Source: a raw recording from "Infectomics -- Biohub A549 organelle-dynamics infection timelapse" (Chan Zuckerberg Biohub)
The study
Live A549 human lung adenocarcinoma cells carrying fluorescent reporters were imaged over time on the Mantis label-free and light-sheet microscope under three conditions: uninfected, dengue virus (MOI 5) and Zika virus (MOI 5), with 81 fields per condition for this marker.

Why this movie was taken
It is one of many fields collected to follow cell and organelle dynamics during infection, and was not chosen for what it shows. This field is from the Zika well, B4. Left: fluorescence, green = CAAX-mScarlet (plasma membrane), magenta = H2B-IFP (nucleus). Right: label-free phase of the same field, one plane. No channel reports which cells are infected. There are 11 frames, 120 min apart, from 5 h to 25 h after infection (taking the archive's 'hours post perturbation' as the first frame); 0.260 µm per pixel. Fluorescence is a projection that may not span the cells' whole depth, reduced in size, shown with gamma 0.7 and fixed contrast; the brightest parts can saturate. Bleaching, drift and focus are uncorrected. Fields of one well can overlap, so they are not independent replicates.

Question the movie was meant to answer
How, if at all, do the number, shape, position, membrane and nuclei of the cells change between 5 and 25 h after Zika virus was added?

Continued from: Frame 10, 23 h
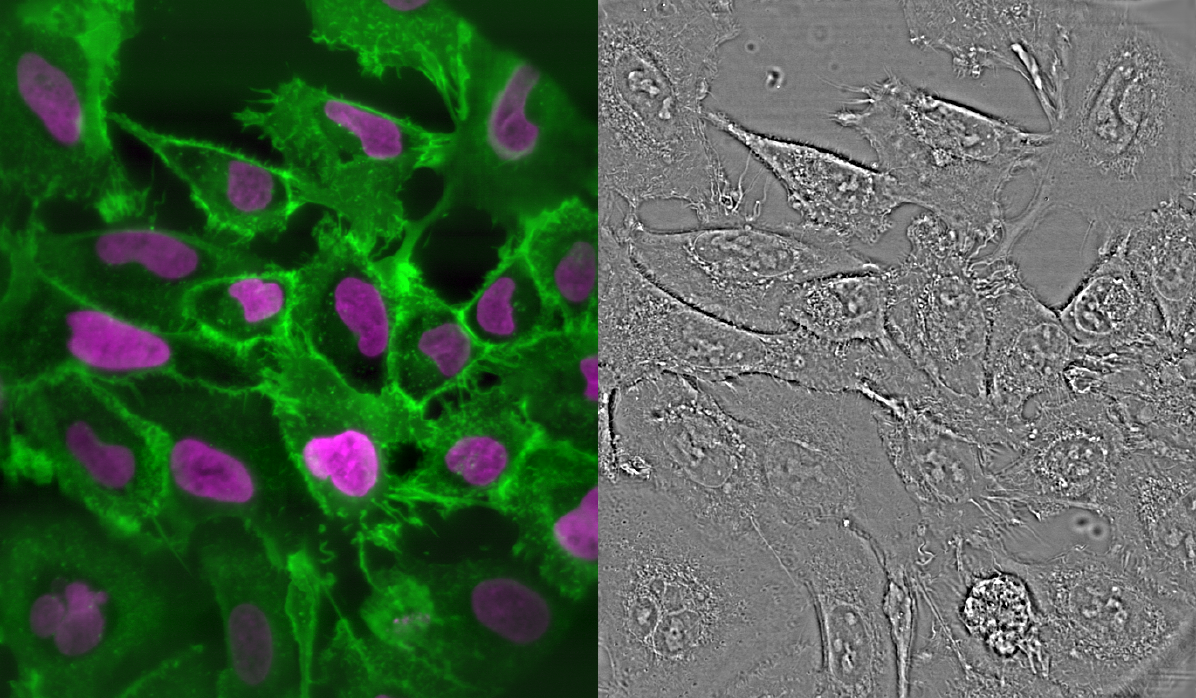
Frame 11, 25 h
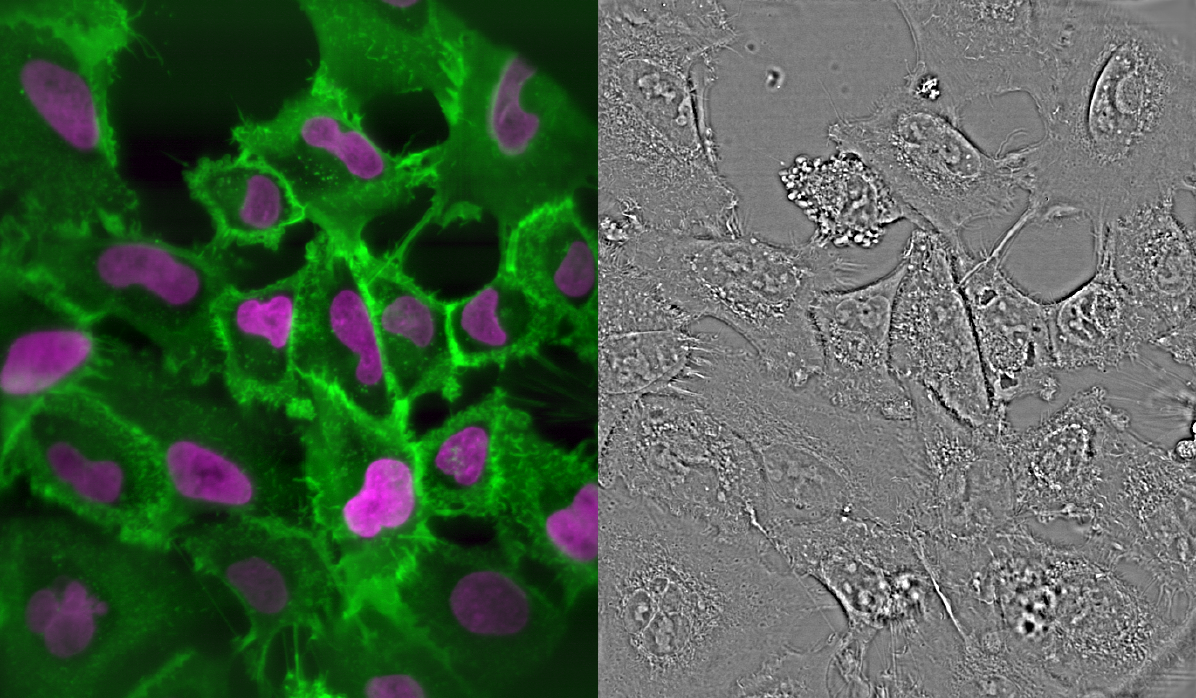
The rounded cell at the bottom has gone without leaving recognisable daughters, which now favours death over division. Two flat cells flanking its site hold clusters of large refractile bodies beside the intact nuclei they already had at 23 h, so they are probably clearing its remains. Normal tissue cells in culture can engulf other cells [PMC6695441], but debris lying on top, Zika-induced vacuoles or daughters outside the projection are not excluded.

A second cell is blebbing. The upper cell with the long process has pulled it in and become compact, with grape-like blebs along its free edge. Its H2B nucleus is unfragmented, and cells with similar blebs at 9 and 11 h went on crawling, so reversible retraction or rounding is at least as likely as early death.

Bent nuclei are now common: about half of those fully in view are indented, and the upper-right one is C-shaped around a granular zone. The central nucleus has stretched further and narrowed near one end, probably under migration forces, and the many-lobed nucleus persists. The bright-H2B cell is leaving at the left, trailing retraction fibres. By 25 h this field shows continual rearrangement, one probable death, a likely mitosis at 15 h whose outcome was not captured, and more deformed nuclei; without infection status, no single event can be assigned to Zika.

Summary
A549 cells crawl by extending ruffled, membrane-rich protrusions, gripping with adhesions and releasing their rear, which leaves retraction fibres. At 5 h seven nuclei are in view and the cells are sparse. From 7 to 19 h, cells repeatedly swap front and rear, make contacts and break them; some nuclei move about 50 µm in 2 h, so many identities are inferred. Nuclei often change shape with the cell: the bright-H2B cell's nucleus was elongated at 5 h, bent at 11 h, straight at 13 h, notched at 15 h and smooth at 19 h, as expected if tension and confinement shape it. One cell rounded at 15 h with compact H2B clumps, probably in mitosis, though its daughters were not traced. By 21 h the cells had closed most gaps, and by 25 h about 21 nuclei are in view. A granular cell at 21 h was a blebbed ball with a bar of condensed H2B at 23 h, and had gone by 25 h while nearby cells held refractile bodies; death is more likely than division. Another cell was blebbing at 25 h.

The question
The movie answers it partly. Number rose about threefold (7 to 21 nuclei), with cells arriving at the edges and probably some division. Sparse uninfected fields filled too (9 to 23 and 11 to 27 nuclei), so this rise is not a Zika effect. Shape changed from isolated, stretched cells to a more connected sheet, and positions shifted throughout. Membrane ruffles, fibres and contacts persisted to 25 h. Nuclei mostly stayed intact but became more indented: 4 of 15 whole nuclei at 5–9 h, 0 of 17 at 13–15 h and 23 of 51 at 21–25 h, counting the same cells repeatedly. In the late period two other fields of the Zika well gave 51 of 79, and three uninfected fields 33 of 130. Late nuclear indentation is therefore the one feature that separates this well from the uninfected one. One well of each was compared, crowding and overlapping nuclei affect the count, and no channel shows infection, so Zika is a plausible cause, not a shown one. One probable death cannot be attributed to the virus.

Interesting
1. Bent nuclei beside granular cytoplasm. At 21 and 25 h the upper-right nucleus curves around a granular zone, and about half the nuclei at 25 h are indented. Zika replication compartments, which gather beside the nucleus in other cells [PMC10754076], the Golgi and centrosome, or crowding could cause this. The rise, and the excess over the uninfected fields sampled, are fairly sure; the cause is unknown. Test by blinded scoring across all fields and replicate wells at matched density, then staining double-stranded RNA, NS3, Golgi and centrosome.

2. Dying or dividing? The blebbed ball at 23 h had a compact H2B bar, and an uninfected cell just as blebbed, with small faint H2B patches, was followed by two nuclei within 2 h. Here no daughters appeared, and two neighbours held refractile bodies, perhaps engulfed debris. Death is moderately likely; engulfment is uncertain. Test with faster imaging, a caspase reporter, a pH-sensitive label on dying cells and optical sections.

3. Two classes of nuclear deformation. Some bends relaxed within 2 h, whereas the many-lobed nucleus persisted from 19 to 25 h. Passing mechanical strain may differ from a fixed defect, such as failed division. Many-lobed nuclei also occur in the uninfected fields, so this one needs no viral cause. The difference in persistence is fairly sure. Test with faster imaging, myosin inhibition, lamin staining and DNA content.

